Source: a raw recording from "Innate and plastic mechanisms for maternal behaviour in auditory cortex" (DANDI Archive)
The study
Virgin female mice can learn to retrieve isolated pups, which emit ultrasonic distress calls, while co-housed with a mother and litter. The authors imaged calcium in excitatory or inhibitory auditory cortex neurons during pure tones, pup calls and tempo-morphed calls. They ask how much of the cortex's sensitivity to pup calls is innate, and how pup experience and oxytocin shape it.

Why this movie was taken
It is one of many recordings tracking co-housed virgins over time. Mouse NV36 (C57BL/6), tested for retrieval every 12 hours, was imaged in vivo 48 h after she first retrieved pups. Pure tones in half-octave steps were played; sound times are not stored. The single grey panel shows two-photon imaging of a calcium indicator (type not recorded) in excitatory neurons; a cell brightens as calcium rises with firing. The clip covers 59.14 s in 232 frames, about 0.26 s apart, from raw frames 619-852 of 1450. A 3-frame running mean (0.8 s) and slight smoothing blur fast events. Contrast is fixed; motion and bleaching are uncorrected. Scale is not recorded, and the view may be rotated or mirrored. The excerpt was not chosen for its content and may be uneventful.

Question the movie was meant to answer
Do excitatory neurons change brightness while tones are played and, if so, which ones and when?

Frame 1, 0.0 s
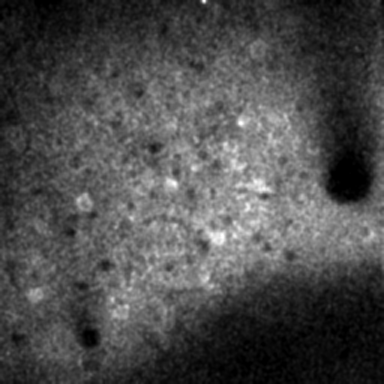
Excitatory neurons of the auditory cortex, probably upper-layer pyramidal cells, sit here in a dense mesh of their own dendrites and axons, the neuropil, which gives the diffuse grainy glow. Tone-driven input from the thalamus and neighbouring cortex depolarises these cells. Their spikes open voltage-gated calcium channels, and the indicator brightens within a fraction of a second, then fades over about a second or more as calcium is cleared. Inhibitory neurons limit these responses but carry no indicator, so some of the small dark gaps may be their cell bodies; others are probably capillaries or weakly labelled cells. Large vessels, whose blood absorbs light, probably account for the round black hole and the broad dark band.

The tones test which neurons prefer which frequencies two days after this virgin began retrieving pups. In awake rats, sounds drove strong firing in fewer than 5% of auditory cortex neurons at any instant (PMC2214813), so few cells may respond to any one tone here.

At this moment a few somata stand out. Some are rings, with indicator in the cytoplasm and little in the nucleus, as expected of healthy cells; a few are brighter and more filled. These could be firing or simply express more indicator, and one frame cannot separate the two. Most cells blend into the neuropil, consistent with low firing, although in mouse visual cortex population imaging usually missed single spikes (PMC8060029).

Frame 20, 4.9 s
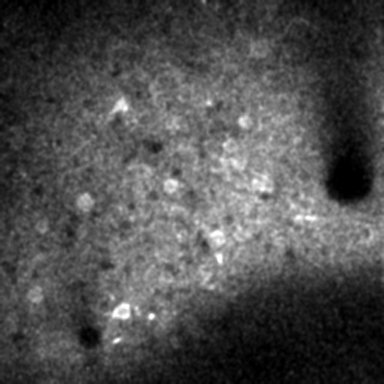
Several neurons now stand out almost together. Between about 4.1 and 4.9 s, a ring-shaped soma near the small dark vessel goes from faint to among the brightest, and a triangular, pyramidal-looking soma appears on the far side of the field with short bright pieces, probably dendrites or axons. Near-synchronous spiking that lets in calcium would explain this, whether driven by a tone or spontaneous; without sound times the two cannot be separated. The neuropil brightens by about 5% across the field at the same moment, as weak shared input to many dendrites and axons would produce, though a shifting plane could account for part of so small a rise.

Tissue movement is a rival for some of this. Some dark gaps fade, a thin fibre appears and a steady ring-shaped cell looks more filled, as if the focal plane had shifted. But the two somata brighten several-fold, far more than the steady cells around them, so calcium entry is the better explanation for them. Two bright spots near the active ring had also flared near 2.0 s while the ring itself stayed faint, which fits repeated activity in small processes.

Another ring-shaped cell stood out at 3.3 s and had largely faded by 4.1 s, probably a small transient. The few somata bright from the start changed little, so higher expression or resting calcium is more likely than bursts.

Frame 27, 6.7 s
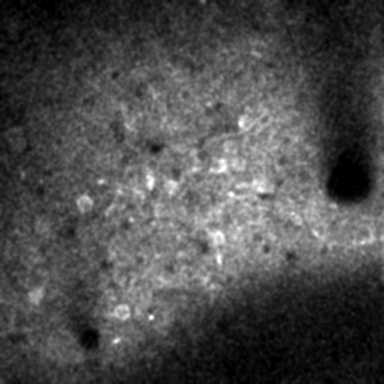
The group that brightened together is returning toward baseline while different neurons and processes take its place. The pyramidal-looking soma fades steadily from 5.1 s and has nearly gone by 6.1 s, and the ring-shaped soma by the small vessel dims over the same second. That gradual decline is what calcium clearance would produce after a brief burst. A mid-field neuron follows its own course: its ring brightens at 5.1 s, peaks around 5.4 s and is lost by 6.1 s.

From 6.1 to 6.7 s a crescent-shaped soma edge, a compact elongated body and a string of short bright pieces emerge, along with a thin curved fibre and a process below the large vessel. Staggered spiking, perhaps to successive tones, could explain this. But so many partial profiles and fibres also suggest tissue moving through focus, as does a steady cell that has gone from filled back to a ring. The large vessels hold position, so any movement is probably mainly in depth. The smooth fades look more like calcium; the new fibres are less certain.

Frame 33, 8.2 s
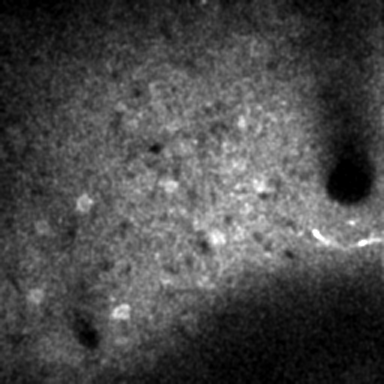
The ring-shaped soma by the small vessel has probably fired a second burst, and a dendrite or axon elsewhere has taken in calcium, while the tissue also shifts somewhat in depth. The soma had settled to a plateau by about 6.7 s, then climbs to a second peak near 7.4 s as bright as its first, and loses roughly half of the added signal by 8.2 s. The process below the large vessel brightens from 6.4 s, peaks near 7.9 s and is still bright at 8.2 s, several times above its starting level. Steady somata show no comparable rise, so sustained calcium entry is the more likely cause for both, although a well-labelled process reaching focus remains possible.

Other profiles leave together. Between 6.9 and 7.7 s the compact elongated body, the string of short pieces, the thin curved fibre and the two bright spots near the ring-shaped soma all fade, and the crescent-shaped soma edge dims among fainter neighbouring outlines. Clearance after brief activity could do this. But from about 7.7 s the small vessel's round profile lengthens, as a tilted vessel would if cut at another level, and the steady ring-shaped cell fills in part. Calcium would not reshape a vessel, so movement contributes. Nothing here can be tied to a tone.

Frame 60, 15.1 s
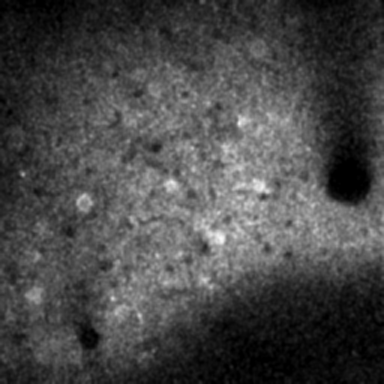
Brief calcium entry into individual dendrites or axons now seems likely for the brightest processes. The process below the large vessel dims by 9.2 s, unevenly along its length, and is nearly gone by 10.5 s. A short rod below a steady bright soma emerges from 8.4 s, peaks near 9.2 s and has faded by about 10.5 s, and another short process beside the ring-shaped soma flares near 9.5 s. A differently angled piece appears near the rod's place at 13.8 s and is gone by 15.1 s. Neighbouring somata and the large vessel barely change. Spikes spreading into dendrites, or local dendritic spikes, could do this; the parent cells cannot be identified.

The ring-shaped soma by the small vessel keeps fading, with a small bump near 10.8 s, to a faint outline by 11.8 s, consistent with calcium clearance. But that vessel becomes rounder again, and the steady ring-shaped cell regains its dark centre, so depth movement still contributes. After about 10.5 s the local network is quiet apart from isolated spots. No population-wide response appears, and no change can be matched to a tone.

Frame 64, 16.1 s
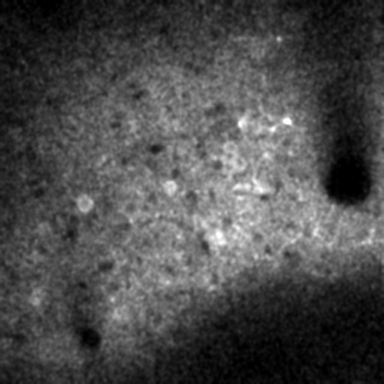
A few small processes probably take in calcium while the cortex shifts slightly. Compact bright spots joined by short pieces appear near the large round vessel by 15.9 s and strengthen by 16.1 s, rising several-fold above their surroundings, while nearby steady somata change far less. Active dendritic or axonal segments would look like this. Branching fibres are only beginning to show below that vessel, along the course of the process that was bright near 8 s; the same fibres becoming active again is a plausible reason.

Movement is real in this interval. The tissue is displaced by a fraction of a cell's width between about 15.6 and 16.1 s, the steady ring-shaped cell becomes less hollow without fully losing its dark centre, the soma near the field edge fades, and a compact bright soma mid-field gives way to an elongated, branched profile, which firing alone would not produce. The large vessels hold position, so the sideways part of the movement is small and some of it is probably in depth. The running mean would also turn an abrupt shift into a gradual rise. The spots are therefore probable calcium events, while the reshaped soma is better read as movement, and neither can be tied to a tone.

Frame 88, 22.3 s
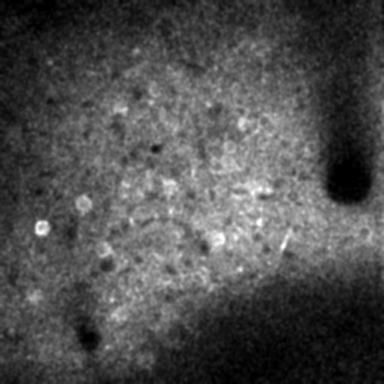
One excitatory neuron near the field edge has probably just fired a burst, and part of the surrounding network is joining it. Its ring-shaped soma, at most a faint outline through 21.8 s, is the brightest cell by 22.3 s. The signal fills its cytoplasm and leaves the nucleus dark, as expected when spikes open calcium channels in a healthy cell. A nearby steady soma barely changes, so a shared shift in depth is unlikely to explain a rise this large. Two other somata brighten modestly, a thin straight process, probably a dendrite or axon, lights up below the large vessel, and the neuropil glows about 5% brighter across the field. Shared input, from a tone or from the animal's own state, could recruit these together; the tissue had been displaced until about 21.8 s, just before.

Earlier, the spots near the large vessel faded by 19.2 s, while fibres below it brightened along the course seen near 8 s, peaked near 17 s and dimmed over about two seconds. The ring-shaped soma by the small vessel rose again, more weakly, near 18 s. Their different timing, with most somata stable, fits local calcium entry and clearance. Around 20.5 to 21.2 s few cells stood out, consistent with sparse firing.

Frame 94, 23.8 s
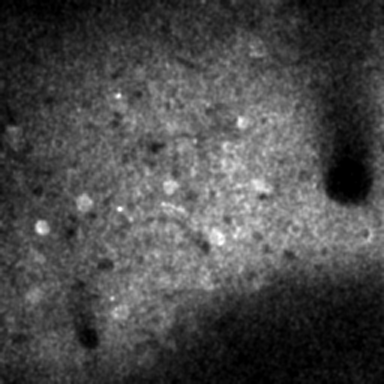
The network's shared activity has peaked and is subsiding. The field-edge neuron is brightest around 22.5 to 22.8 s, more than five times its resting contrast, and dims steadily to 23.8 s while still standing out, as expected when spiking slows or stops and calcium is cleared. A ring-shaped soma beside a dark gap rises and falls with it, peaking near 22.5 s and nearly gone by 23.3 to 23.6 s, and the straight process below the large vessel brightens, gains a branch-like extension and fades. The neuropil peaks about 7% above its usual level near 22.5 s and falls back. Steady somata nearby barely change, so these cells and processes probably received common input, whether or not a tone supplied it.

Depth movement is still likely around 23.0 to 23.3 s. The small vessel widens into a ragged profile, a thin dark capillary-like line appears nearby, the steady ring-shaped cell loses its dark centre, and a mid-field soma becomes rounder. The bursting cell's dark nucleus does not return as the signal falls, so its plane may have changed too. A beaded curved process and two compact spots emerge at the same time, peaking near 23.6 s. They outshine their surroundings too strongly for the shift alone to be a comfortable explanation, but their calcium entry is less certain.

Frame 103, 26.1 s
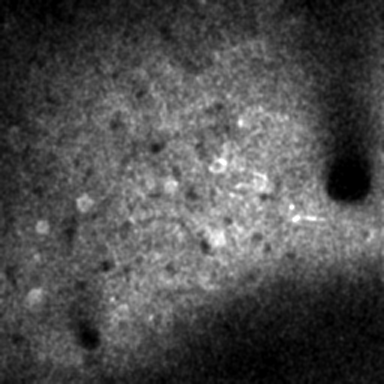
A new group of excitatory neurons and processes has probably begun firing, within about half a second. Between 25.6 and 26.1 s, a mid-field soma that had shown only a small bright spot becomes a clear ring, in the place where a crescent-shaped edge was bright near 6.7 s. A curved soma edge with short branches brightens beside it, and a straight process with compact spots lights up near the large round vessel, where a similar bar had flared near 5.4 s. Two steady somata nearby barely change, which favours calcium entry into particular cells. Shared input, including a tone, could explain the near-synchrony, but so could spontaneous activity.

Movement still contributes: the tissue had been displaced near 25 s and is returning, another soma shrinks to a compact spot over the same half second, and the steady ring-shaped cell becomes less hollow.

The neuron that burst by 22.3 s dims until about 24.8 s, then stays modestly bright, consistent with calcium clearance. The beaded process and compact spots seen at 23.8 s are nearly gone by 24.6 s; the capillary-like line also fades, so a return of the earlier plane may explain part of their loss.

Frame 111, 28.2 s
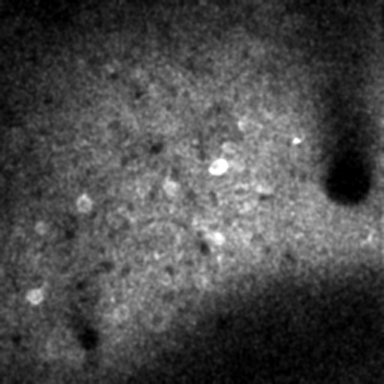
The mid-field neuron that became a clear ring by 26.1 s is probably firing in a sustained train, so that calcium accumulates faster than it is cleared. Its soma brightens smoothly for about two seconds to 28.2 s, becoming the brightest cell, while steady somata nearby show no comparable rise. This is a strong candidate response, but a tone cannot be told from spontaneous firing. Its dark nucleus almost disappears within two seconds. Bright cytoplasm above or below the nucleus, a small depth shift or the display limit could explain that, so the rise may not be purely calcium.

Its apparent partners do not follow it. The straight process and spots near the large round vessel vanish between 26.4 and 26.9 s, and the curved soma edge blurs into a patch as small dark gaps change. A single brief calcium pulse in those processes would end this way, so a shared start followed by continued firing in only one cell remains possible; movement could also have carried the soma edge out of focus.

A second neuron, a steady soma near the field edge on the side of the small vessel, has just begun to brighten sharply at 28.2 s, a probable transient of its own. A compact spot near the large vessel, bright from 27.9 s, may be a briefly active process.

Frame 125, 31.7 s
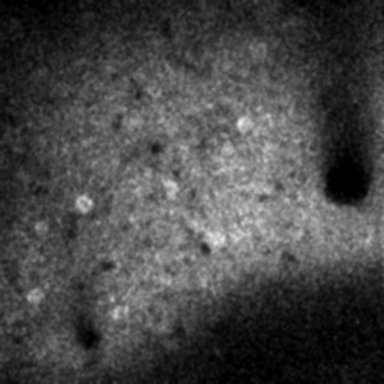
The mid-field neuron has probably stopped firing its strong burst and is clearing calcium, before movement takes it out of view. Its soma stays very bright through about 28.7 s, then dims gradually to 30.5 s as the dark nucleus reappears. That return makes a saturated display more likely than a lasting depth shift as the reason the nucleus vanished at 28.2 s. The final loss is too abrupt and shape-changing to be clearance alone: between 30.5 and 31.2 s the ring breaks into short pieces, and by 31.7 s almost nothing remains. By then the horizontal process beside it has also faded, the soma by a small dark gap has lost its crisp outline, and another soma has gone from a partial to a rounded profile, as a depth shift would produce.

The soma near the field edge dims between 28.7 and 30.0 s, which fits a brief calcium transient. The compact spot near the large vessel is nearly gone by 28.7 s, too briefly seen to interpret. No change can be tied to a tone.

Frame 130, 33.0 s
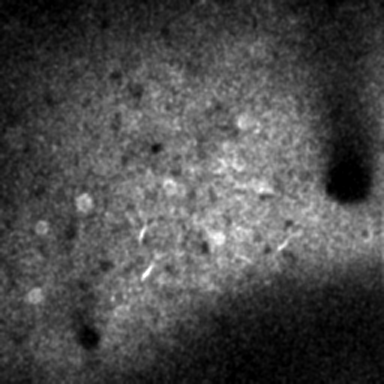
Several dendrites or axons probably take in calcium just as the cortex returns from a shift. Three short, straight or gently curved processes emerge well apart from one another: one is faint at 32.5 s and outshines the somata by 32.8 s, while another strengthens until 33.0 s. They rise far above the neuropil around them while steady somata stay much the same, and their common timing suggests branches of one active neuron or a shared input. No soma shows a clear burst, so a parent cell cannot be named.

Movement remains a rival. The tissue was most displaced near 32.0 s and is coming back by 33.0 s: the horizontal process lost by 31.7 s reappears from 32.3 s, the small vessel's profile is rounder, small dark gaps have changed and a soma near that vessel has faded. The running mean would turn a sudden return into a similar rise. But a similar displacement near 25 s brought none of these three processes into view, which makes focus alone a weaker explanation.

Short bright pieces also gather at the site of the neuron that fired from 26 s. They are probably its edges and those of its neighbour, which supports movement as the cause of its abrupt loss.

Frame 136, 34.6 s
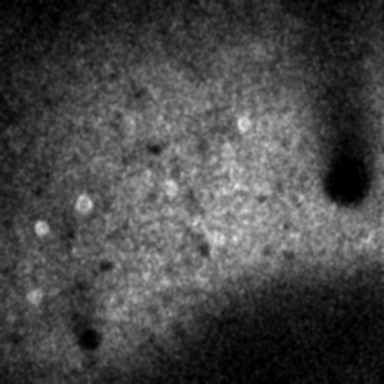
The excitatory neuron near the field edge that burst near 22.5 s has probably fired again. Its soma, beside the steady ring-shaped cell, brightens from 33.3 s, is the brightest cell by about 33.8 to 34.1 s, at roughly three quarters of its earlier peak, and is dimming by 34.3 to 34.6 s. The neighbouring soma toward the small vessel does not brighten with it, which favours calcium entry into this cell over a shared shift. Two bursts about 11 s apart mark it as one of the most active cells in view, but whether both followed tones cannot be told.

The short straight processes fade over about half a second after 33.3 s and are nearly gone by 34.1 s, while the soma by the dark gap and the horizontal process still persist. That order makes calcium clearance from dendrites or axons plausible, though thin fibres also leave focus sooner than somata.

Movement probably dominates afterward: by 34.6 s the steady cell and another soma show clear dark centres, while the soma by the dark gap and the horizontal process have faded as the tissue is displaced again.

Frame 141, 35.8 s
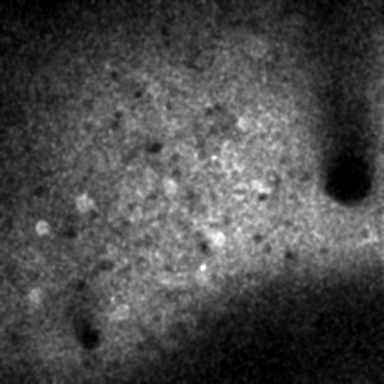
The cortex is probably drifting in depth again, and this accounts for more of the change than firing does. The steady ring-shaped cell loses its dark centre and dims by 35.8 s, the mid-field ring nearer the large round vessel does the same from about 35.1 s, the small vessel's profile lengthens, and many small dark gaps sharpen. The soma by the dark gap brightens over about a second and the horizontal process returns. This pair has repeatedly come and gone with such shifts, so neither is good evidence of a tone response. A faint ring-shaped soma near the small vessel probably enters focus the same way.

The neuron that burst near 34 s dims further by about 35.1 s and then levels off, which fits calcium clearance, although its neighbour also fades slightly.

Two compact spots, one building from 35.3 s and one prominent only at 35.8 s, could be local calcium entry in dendrites or axons, or small processes reaching focus.

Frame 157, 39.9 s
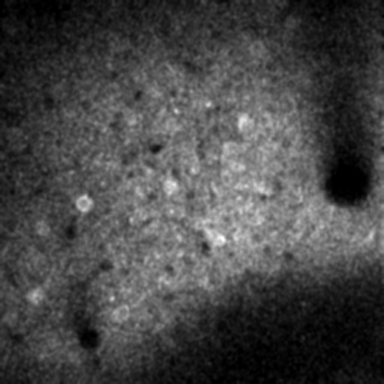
No strong new burst is visible in a soma, and most of the change is earlier activity subsiding while the cortex drifts in depth. The field-edge neuron that fired near 34 s fades markedly by 37.1 s and stays faint, while the steady ring-shaped cell does not fade with it. Continued calcium clearance is the likely reason, perhaps helped by a plane change. The other field-edge soma, which had flared near 28.5 s, brightens modestly again from 37.1 to 37.6 s, a possible small transient.

The compact spot that was building at 35.8 s lengthens and stays bright at 36.6 s, dims by 37.1 s and is gone by 37.9 s. The soma by the dark gap and its horizontal process are still visible throughout, so brief calcium entry into a dendrite or axon is the more plausible cause.

Movement better explains the rest. A steady mid-field soma rounds up at 37.9 s, then shows a dendrite-like extension by 38.7 s as a dark, curved, probable capillary appears. By 39.9 s that capillary and the horizontal process have faded, and the steady ring has regained its dark centre. Nothing can be matched to a tone.

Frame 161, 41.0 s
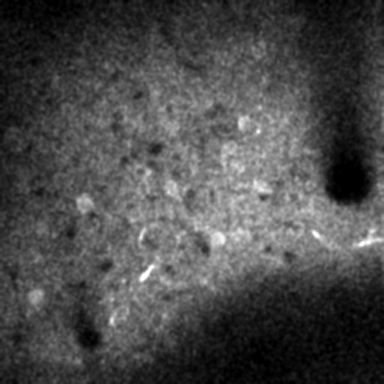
A set of dendrites or axons has probably become active together, and it includes processes that were active before. From 40.5 s, a tapered rod, a curved process in mid-field and pieces below the large round vessel that reach toward the field edge emerge together, and by 41.0 s several outshine every soma. The rod and the curved process lie where two of the three straight processes lit up near 33 s, and the pieces below the vessel follow the course of the fibre that was bright near 8 and 17 s. The same branches returning, with the rod and curve again paired, fits repeated calcium entry into particular neurons, by back-propagating spikes, local dendritic spikes or active axons.

The cortex also shifts: the tissue is most displaced near 40.6 s, the steady ring-shaped cell loses its dark centre, the soma by the dark gap loses its tapered extension and becomes round, and the small vessel's profile grows less regular. Focus could add to the brightness. But equal or larger displacements near 25, 32 and 34.8 s did not bring this set into view at their extremes, so movement alone is an unlikely cause. No soma shows a clear burst yet, and nothing ties the event to a tone.

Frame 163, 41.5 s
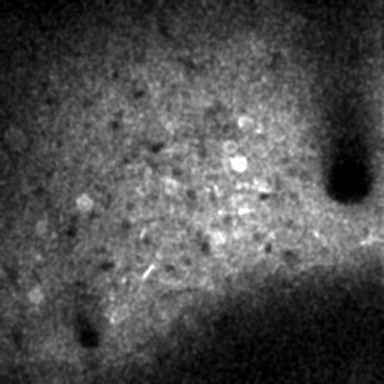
A mid-field excitatory neuron has probably just begun a strong burst. Its soma, at the place where a ring-shaped cell briefly stood out at 3.3 s and next to the neuron that fired from 26 s, is a faint patch at 41.0 s, brightens slightly by 41.2 s, then outshines every other cell by 41.5 s, as rapid calcium entry through voltage-gated channels would produce. An adjacent soma sharpens into a ring without brightening nearly as much, which favours firing in this particular cell. Its nucleus is not dark, perhaps because the display is saturated or the plane misses the nucleus.

The neuropil also brightens by about 6% across the field, and short bright pieces appear near the neuron, so shared input, possibly tone-driven, could be activating many dendrites and axons along with it. Movement remains a lesser rival: the tissue is returning from its displacement near 40.6 s, the soma by the dark gap loses its crisp edge and the small gaps change shape.

The rod thins while the curved process and those below the large round vessel dim at differing rates. Gradual calcium clearance fits, helped perhaps by the changing plane. The burst cannot be matched to a tone.

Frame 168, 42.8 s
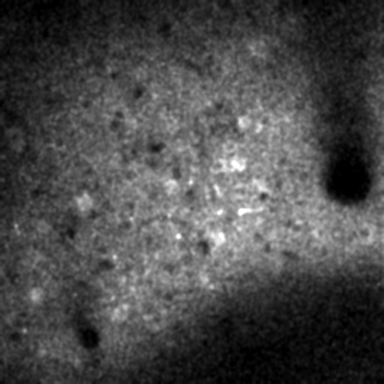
The neuron that burst at 41.5 s has probably stopped firing strongly and is clearing calcium. Its soma stays the brightest through about 42.2 s, then dims over the next half second. The tissue holds nearly still from 42.0 to 42.8 s, so a plane change is not needed to explain the decline. As its glow weakens, the compact soma gives way to an irregular patch with side pieces, probably its own edges and neighbouring profiles, and the adjacent ring nearly vanishes. The neuropil, which peaks about 8% above its usual level near 41.7 s, falls back over the same period.

Nearby short processes and a compact spot strengthen until about 42.0 to 42.2 s, slightly after the soma brightened. The paired pieces then dim, while a horizontal process remains bright but thinner. A few spots elsewhere in the field flare briefly at 42.0 to 42.2 s. Local calcium entry into dendrites or axons is likely, perhaps from the same shared input, but their link to this neuron cannot be traced. The rod fades gradually over the same period, as clearance would produce. The burst is a good candidate response, but it cannot be assigned to a tone.

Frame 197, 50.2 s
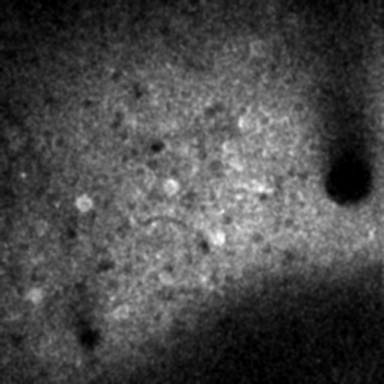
The local network has fallen quiet: the neuron that burst at 41.5 s has returned close to baseline and no other soma shows a comparably strong burst. Its soma is already a weak patch by 44.0 s and stays faintly visible in place through 50.2 s, as expected after calcium clearance. The bright short processes around it are also largely gone by 44.0 s, while the soma by the dark gap stays bright, so they probably carried brief calcium entry.

The small events that remain return to earlier sites. A compact spot near the field edge at about 43.3 s lies where one flared near 17 s; the thin process seen only around 47.6 s beside the dark curved capillary lies where the beaded process was bright near 23.6 s; and an elongated body near 48 s lies where one was bright at 1.5, 6.7 and 18 s. Weak repeated activity fits this, although the tissue was displaced near 46 s and thin processes easily leave focus. A steady mid-field soma goes from ring to triangular to rounded, and the capillary is sharpest at 50.2 s, so drift continues. The steady ring-shaped cell brightens modestly near 48.7 s, with a dark centre, then dims; a small transient is likely. Sparse firing fits this interval, but without sound times it cannot show that tones failed to evoke responses.

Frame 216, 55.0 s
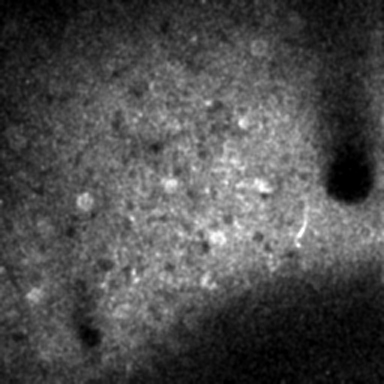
Brief calcium entry into a few dendrites or axons is likely, but no soma shows a clear strong burst, and depth movement accounts for much of the remaining change. Around 51.7 s, the soma by the dark gap, its horizontal process and the steady mid-field soma fade together while the tissue is displaced. All three recover by about 53 s, which favours a plane shift and return over synchronized firing.

A compact spot near the large round vessel brightens from 50.7 s, peaks near 51.0 s and is fading fast by 51.7 s. It lies where a spot flared near 28 s, so the same small process has probably been active twice. Another, beside the faint mid-field patch, peaks at 52.7 s while the plane is returning and is lost by 54.3 s; it could be a local calcium transient or a small profile crossing focus.

By 55.0 s a thin, curved dendrite or axon near the large vessel outshines the somata, though it was not visible at 54.3 s. So fast and local a rise suggests calcium entry, but the mid-field soma flattens and the dark capillary weakens as the tissue drifts, so focus may contribute. No change can be matched to a tone.

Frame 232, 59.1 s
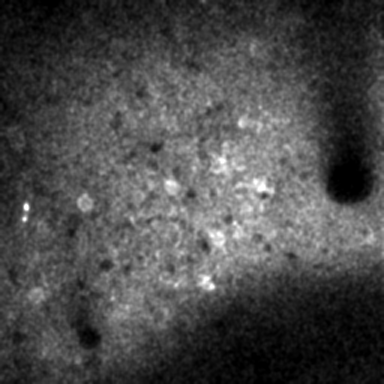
The mid-field neuron that fired its sustained train from 26 s has probably become active again, and a few dendrites or axons flare around it. Its soma glows faintly from about 55 s, brightens more clearly from 56.8 s, peaks near 58.4 s at about three quarters of its earlier strength and dims slightly by 59.1 s. Modest firing would explain this, though its outline remains irregular and the tissue has drifted further here than at most other times.

Brief calcium entry is also likely in the curved process near the large vessel. It reaches full brightness by 55.3 to 55.8 s as a second process beside it lights up; the second is nearly gone by 56.3 s, while the curved one fades by about 57.1 s. The soma by the dark gap and the steady mid-field soma stay visible throughout, which argues against a simple loss of focus, although thin fibres still leave focus easily.

Short bright pieces below the steady soma are prominent from about 58.1 to 58.9 s, while two compact spots beyond the steady ring-shaped cell appear near 58.4 s and strengthen by 59.1 s into the sharpest local rise of the clip. These are probably local calcium transients. The clip closes with candidate activity in one known neuron and several processes, none of it assignable to a tone.

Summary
Excitatory auditory cortex neurons combine thalamic and cortical input under inhibitory restraint. When they spike, voltage-gated channels admit calcium and the indicator brightens; it fades as pumps and buffers clear the calcium. Firing here was probably sparse, and most somata stayed near neuropil brightness throughout.

A few neurons produced the candidate bursts, and several did so repeatedly. The ring-shaped soma near the small vessel rose near 5.0 and 7.4 s, and weakly near 18 s. One field-edge neuron fired near 22.5 and again near 34 s. One mid-field neuron climbed smoothly from 26 to 28.7 s, suggesting a sustained train, and had weaker rises near 6.7 and 58.4 s. Its neighbour burst at 41.5 s after a small rise at 3.3 s. A second field-edge soma flared near 28.5 s. Most lost half their added signal within about half a second to one and a half seconds. Dendrites or axons flared at recurring places, such as the fibre below the large vessel near 8, 17 and 41 s and a paired rod and curve near 33 and 41 s. Activity came in bouts: the neuropil rose about 5 to 8% across the field near 4.6, 22.5 and 41.7 s, with quieter spells near 10-12, 20-21.5 and 44-50 s. The tissue was displaced near 16, 21.5, 25, 28.7, 32, 34.8, 40.6, 46 and 51.7 s, reshaping somata and small profiles, so the weaker events remain uncertain.

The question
Partly. Some excitatory neurons very probably changed brightness. The best cases are the field-edge neuron at 22.5 and 34 s, beside a stable soma; the mid-field neuron at 26-29 s; its neighbour at 41.5 s; the ring-shaped soma near the small vessel at 5.0 and 7.4 s; and the second field-edge soma at 28.5 s. Each rose far above the change that the measured movement would predict. Bright processes, as at 16.1, 33 and 41 s, are probably calcium too: the paired rod and curve returned at the same place, and were missing at the extremes of similar displacements near 25, 32 and 34.8 s. The movie cannot show that any tone caused a change, which frequencies cells prefer, or whether quiet cells failed to respond. That needs sound times, repeated trials and motion-corrected traces.

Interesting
1. Processes and compact spots sometimes outshone every soma, as at 41.0 s and in the paired spots at 59.1 s, and several returned at the same site. Local dendritic spikes, back-propagating spikes or active axons could do this without a visible parent cell. Confidence that calcium is involved is moderate; which of these it is remains a guess. Fast volumetric imaging with a calcium-independent second label would test it.

2. The neuropil tended to brighten about a second after the tissue moved, a weak link but above chance in this clip. Brief body twitches of an aroused mouse could move the brain and change cortical activity. In other work, such twitches occurred spontaneously and were also triggered by pure tones, and some auditory cortex neurons followed them (PMC13326863). Movement could therefore mimic or accompany a tone response. Confidence is low to moderate; recording face, whiskers and pupil alongside sound times would test it.

3. The strongest bursts at 22.5 and 41.5 s each involved one dominant neuron, but other somata or processes and the neuropil rose with them. Shared input reaching many cells, of which few fire strongly, could explain this; so could a common change in arousal, and a brief change in illumination or blood absorption is not excluded for the small neuropil rise. Confidence is low, given three bouts in one plane. Longer recordings with silent trials, followed by reduced local inhibition, would test whether more neurons then fire together.

